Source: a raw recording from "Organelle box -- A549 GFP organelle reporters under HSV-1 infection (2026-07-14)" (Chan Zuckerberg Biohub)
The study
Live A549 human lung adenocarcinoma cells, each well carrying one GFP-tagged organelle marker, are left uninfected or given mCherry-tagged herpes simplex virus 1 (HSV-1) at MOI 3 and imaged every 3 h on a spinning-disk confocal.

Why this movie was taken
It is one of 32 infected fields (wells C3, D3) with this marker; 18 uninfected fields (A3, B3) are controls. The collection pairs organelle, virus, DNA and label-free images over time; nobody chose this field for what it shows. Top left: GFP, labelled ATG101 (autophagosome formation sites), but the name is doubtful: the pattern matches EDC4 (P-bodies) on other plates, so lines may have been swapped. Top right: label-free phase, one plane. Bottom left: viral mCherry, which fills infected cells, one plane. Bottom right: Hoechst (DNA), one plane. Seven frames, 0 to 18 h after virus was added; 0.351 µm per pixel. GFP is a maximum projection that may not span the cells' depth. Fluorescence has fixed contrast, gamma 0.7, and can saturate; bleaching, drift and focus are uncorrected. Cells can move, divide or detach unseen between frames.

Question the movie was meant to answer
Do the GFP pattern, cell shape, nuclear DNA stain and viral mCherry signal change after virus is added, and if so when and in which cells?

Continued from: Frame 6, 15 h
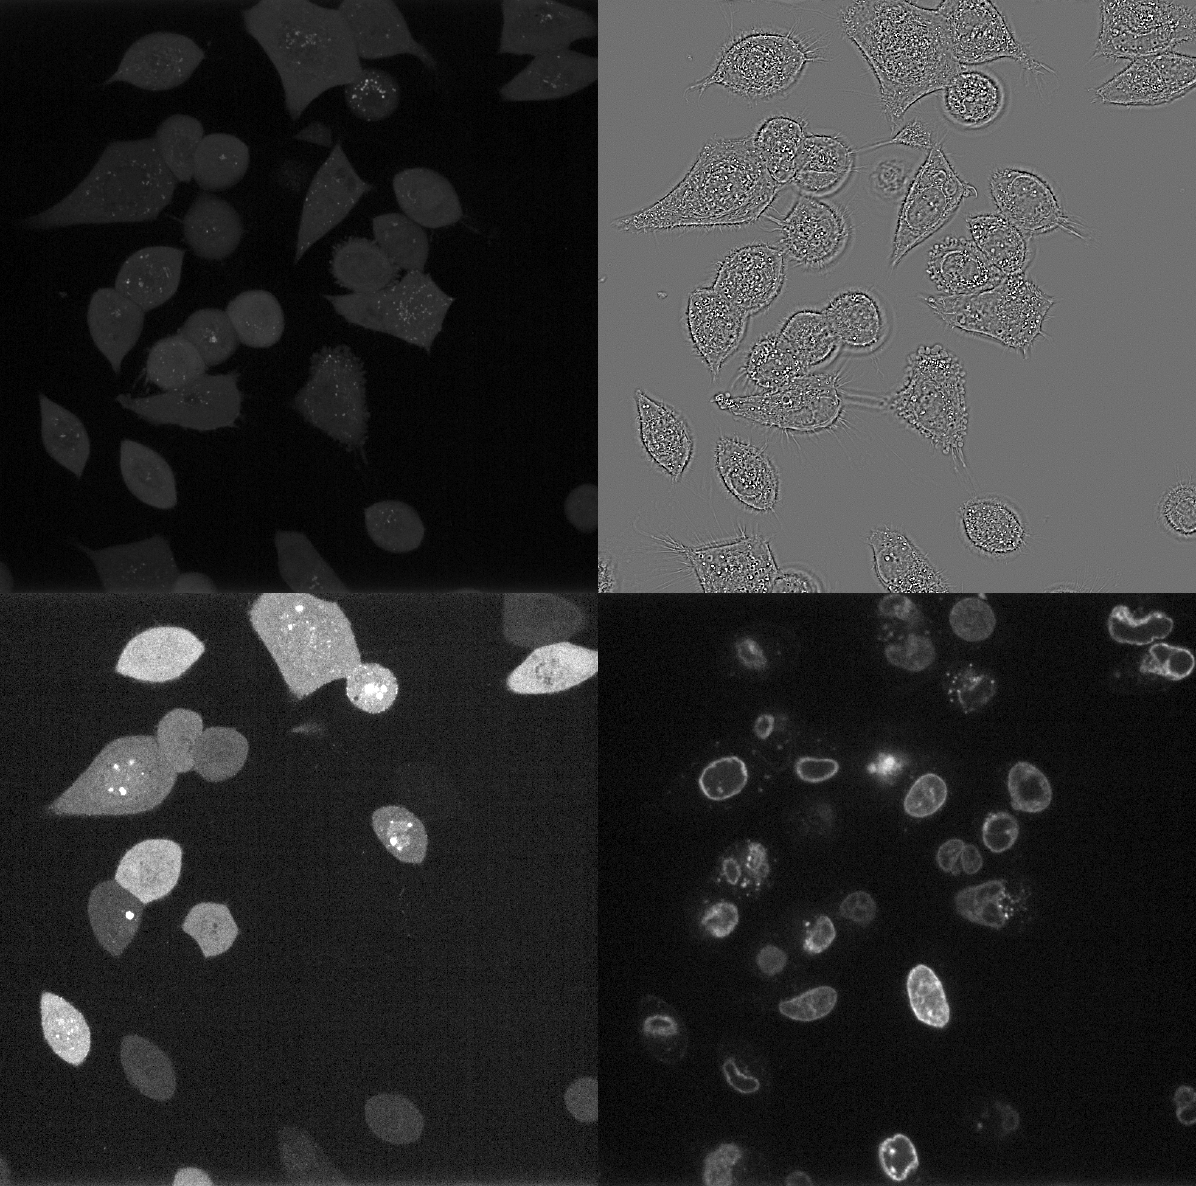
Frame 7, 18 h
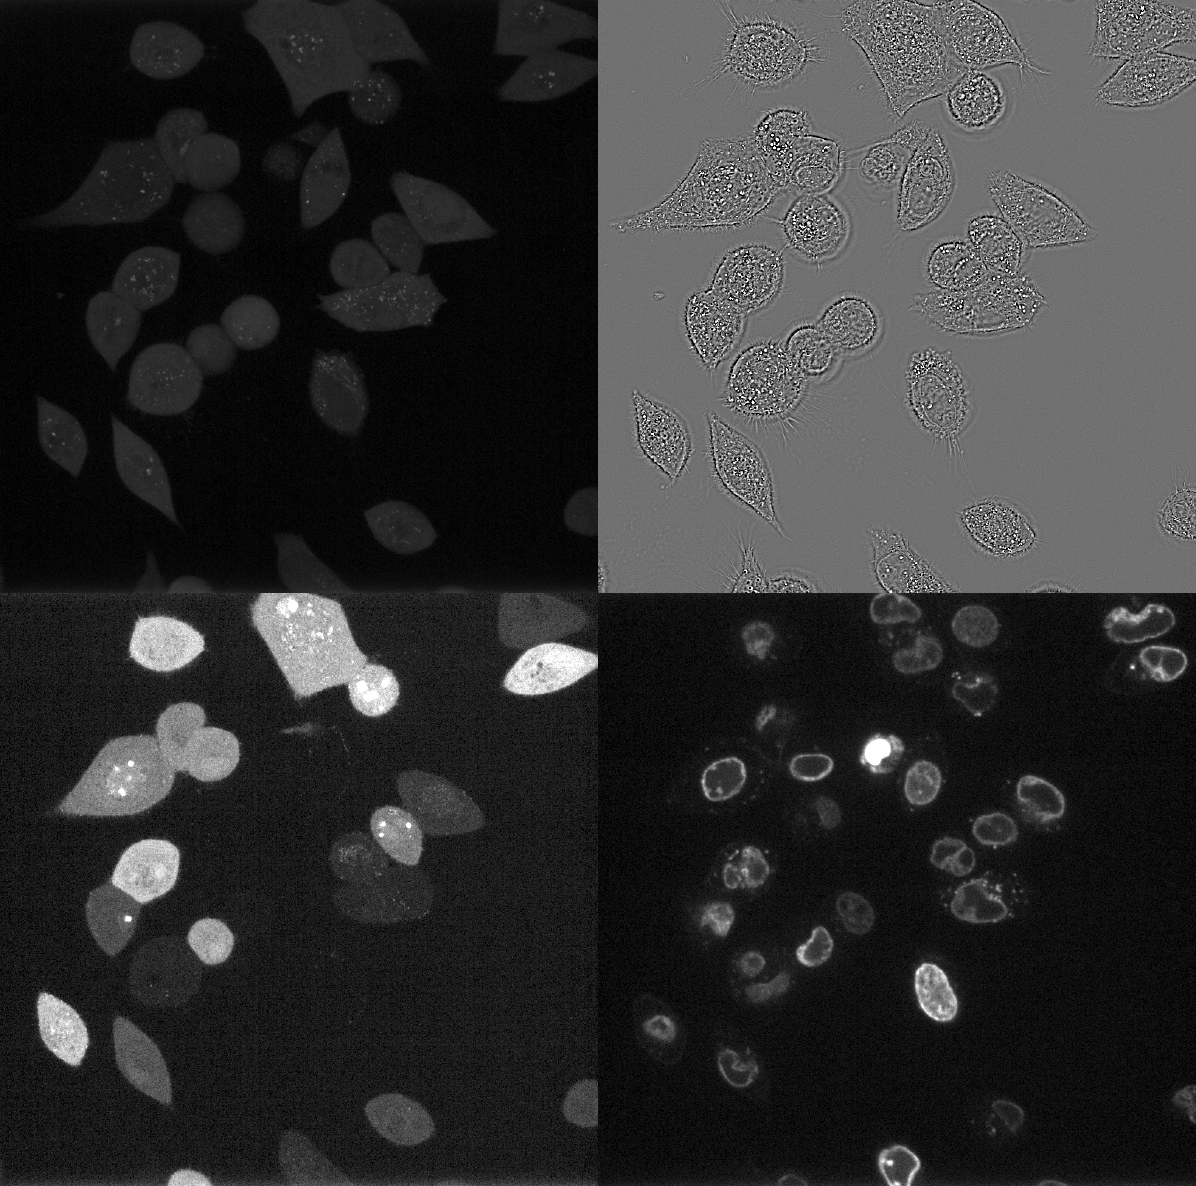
Infection is now spreading through the right-hand island, one of the last groups to turn positive. mCherry rises from barely detectable in its upper cell and appears in the rounded and puncta-rich cells around the early positive one, with fine grains in the rounded cell. The puncta-rich cell's nucleus has gone from textured to a Hoechst rim, as expected if replication compartments are expanding. Delayed first-round infection or spread from neighbours could explain the timing. The lower bleb-edged cell has contracted into a compact oval that still has knobbly edges; its cytoplasm stays reporter-negative and its nucleus evenly textured.

On the left, a rounded cell and the spread cell beneath it now appear as one large, faintly mCherry-positive body with two nuclei. At 15 h their GFP levels met at a sharp step; now GFP is intermediate and continuous across the body, as mixing of their cytoplasm would produce. HSV-1 glycoproteins can fuse cells, so fusion is the likelier reading, although overlap or engulfment cannot be excluded between frames 3 h apart.

The dying cell's chromatin is again a dense, bright mass, in a body back in focus. GFP puncta have dimmed in the compact infected cell, where mCherry foci persist, yet remain in the puncta-rich cell, so no uniform response emerges by 18 h.

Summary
HSV-1 commandeers the nucleus to express and replicate its genome, and these A549 cells entered that program out of step. At 0 h most were spread, with textured nuclei and no detectable viral mCherry. Some retracted by 3 h; three of these were the first clearly reporter-positive cells at 6 h. By then several nuclei had Hoechst at a rim around a dark interior, probably because replication compartments displaced chromatin. From 9 to 15 h, mCherry rose and spread to more cells, and bright foci grew in some, inside the nucleus where this could be resolved. Faint signal reached more of the right-hand island at 18 h, through delayed first infection or secondary spread. Most cells contracted and the island broke into small groups, although some rounded cells elongated again and one upper-edge cell broadened. One small, round cell with a dense nucleus is probably dying; it was out of focus early, so its death cannot be timed. GFP puncta changed differently from cell to cell.

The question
Largely answered. Viral mCherry clearly changes, from none at 0 and 3 h to three clear cells at 6 h, about half of 25 followed cells at 9 h and about 20 by 18 h; the lower bleb-edged cell, a central spindle and a round-nucleus cell at the upper edge are among those still negative. Such staggered onset is known for HSV-1 (PMC5671993). Nuclear DNA becomes marginated in many cells from 6 h, sometimes before mCherry is detectable; three uninfected fields show almost no such nuclei, so this follows infection. Shape changes begin at 3 h and are widespread by 6 h, but do not track reporter level. Cell cover falls from 47% to 25%, while in the uninfected fields cells spread to over 90%, so the contraction also goes with virus. Diffuse GFP falls by over a third here and falls similarly in another field of this well, but uninfected fields end near or above their starting level, so bleaching is an unlikely main cause and host shutoff is a candidate. GFP puncta fade, return or persist without a uniform response; their early drop also occurs in two of three uninfected fields.

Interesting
First, the upper-right neighbours both have marginated chromatin by 6–9 h, yet one is about ten times brighter in mCherry than the other by 18 h; the dim one has levelled off since 12–15 h. Nuclear remodelling may be uncoupled from viral protein output, perhaps through differing genome number or a late block. I am fairly sure of the difference, not its cause; ICP8 and late-protein staining with viral genome FISH would test it.

Second, diffuse GFP also dims in cells that never show mCherry, such as the lower bleb-edged cell (about 40%) and a round-nucleus upper-edge cell (about a third), even as many cells contract. Shutoff protein delivered by the virion could act without reporter expression, but stress or loss of the tagged protein is possible and confidence is moderate. A vhs-deficient virus, with staining for incoming virus and new host protein synthesis, would test it.

Third, two left-hand cells that were reporter-negative at 15 h appear as one faintly positive, two-nucleus body at 18 h, with a continuous GFP level between those of the two cells. This is probably viral fusion, with moderate confidence, because overlap or engulfment remains possible. Membrane labelling with faster 3D imaging, with and without a gB-blocking antibody, would decide.

